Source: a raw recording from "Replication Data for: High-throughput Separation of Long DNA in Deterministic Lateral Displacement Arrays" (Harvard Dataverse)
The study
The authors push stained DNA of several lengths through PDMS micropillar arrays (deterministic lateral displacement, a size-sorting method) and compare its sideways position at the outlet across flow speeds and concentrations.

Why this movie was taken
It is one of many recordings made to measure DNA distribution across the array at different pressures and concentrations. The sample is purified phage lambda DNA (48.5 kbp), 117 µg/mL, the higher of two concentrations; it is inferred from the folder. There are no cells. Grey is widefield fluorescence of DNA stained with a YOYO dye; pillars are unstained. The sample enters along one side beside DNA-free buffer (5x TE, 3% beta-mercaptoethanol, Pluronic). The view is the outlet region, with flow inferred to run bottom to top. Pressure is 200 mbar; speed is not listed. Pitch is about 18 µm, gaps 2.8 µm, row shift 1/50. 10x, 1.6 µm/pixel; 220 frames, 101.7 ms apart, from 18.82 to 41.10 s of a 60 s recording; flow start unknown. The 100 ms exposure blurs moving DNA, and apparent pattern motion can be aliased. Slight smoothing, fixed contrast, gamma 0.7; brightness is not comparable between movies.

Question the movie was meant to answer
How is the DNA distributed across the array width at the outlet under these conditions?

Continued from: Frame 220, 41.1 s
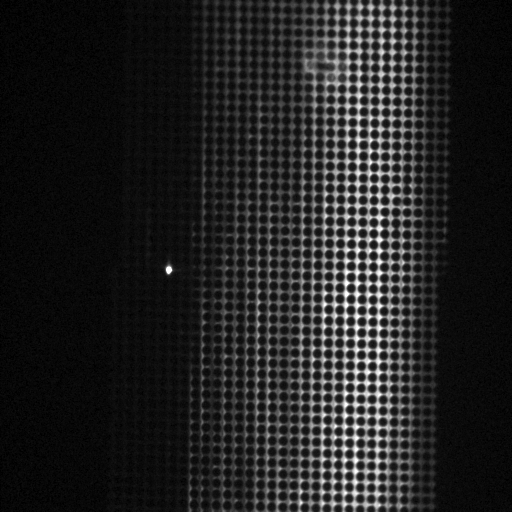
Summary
Pressure drives YOYO-stained lambda DNA between unstained pillars beside buffer. A rigid object as large as an intact coil should be bumped toward the buffer side, the way the pillar columns lean, but DNA can stretch, and overlapping coils can make the solution elastic. From 18.8 to 41.1 s the DNA keeps one overall distribution: a concentrated core toward one wall, a dilute shoulder and a DNA-poor buffer lane. Within it, core flank and border fluctuate by a few columns as differently shaped concentration profiles are carried toward the outlet at about 0.5 mm/s in the core and 0.7–0.8 mm/s in the shoulder. The core narrows and its flank softens by 23.6 s; a sharp step with bright streaks enters by 29.1 s, a steep-sided profile passes at 36.3 s, and a graded one follows by 41.1 s. Core flank and outer border vary almost independently. Diffusion is far too slow for these changes, so flow carries them. Their origin is out of view. In companion recordings lane-to-lane fluctuations at this concentration are about half as strong at 50 mbar, as elastic flow would predict; but 20-fold more dilute lambda also fluctuates at 1000 mbar, so overlapping coils are not required and uneven supply is not excluded. An aggregate stays stuck in the buffer lane throughout.

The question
The movie answers it partly. At the outlet, DNA spans roughly three-quarters of the array width. The brightest lanes, roughly eight columns, lie about three-quarters of the way across from the buffer-side wall, with fewer DNA molecules next to the opposite wall and a long, gradual shoulder toward the buffer. The last quarter is nearly DNA-free. Frames at 18.8, 23.6, 29.1, 36.3 and 41.1 s all show this; their differences show why one frame is not enough and many should be averaged. Because the columns lean toward the buffer side, most DNA lies on the less-displaced side and the shoulder holds the more displaced part. Companion recordings agree: dilute lambda peaks about 30% of the way across from the buffer-side wall at 10 mbar but close to the near wall at 1000 mbar, and this concentrated sample peaks about two columns nearer the buffer at 50 mbar. The movie alone cannot show how far DNA was displaced, because the inlet profile is out of view.

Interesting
1. Two kinds of motion seem to coexist. Concentration patterns in the shoulder keep their pillar column through about 44 rows, as bumped DNA would, whereas stray streaks at the buffer border slow and slip one column back toward the DNA stream (21.5, 28.5–29.5, 32.7 and 38–40 s), as zigzagging DNA would. Stretching of some molecules could explain the difference. Confidence is high in the slips and moderate in the interpretation, since side-wall steps and the aggregate may deflect some DNA. Tracking sparse, differently labelled lambda at high magnification would test it.

2. DNA moves at about 0.9–1 mm/s in the buffer lane, 0.7–0.8 mm/s in the shoulder and 0.5 mm/s in the core. Overlapping coils may slow their own lanes, yet lanes beside the near wall, with little DNA, are also slow. Confidence is high in the speeds, which persist over many exposures, and low in the cause. Fast imaging of tracer beads would test it.

3. DNA is genuinely depleted in the last few columns beside the near wall. Fluorescence there falls to about 12–18% of the peak, but only to 36–47% of the plateau in the same columns at 1000 mbar, so uneven illumination cannot explain it all. Bumping away from that wall, or wall-altered flow, could cause it. Confidence is fairly high in the depletion and low in the cause. A uniform small-dye control and a view of the inlet would test it.

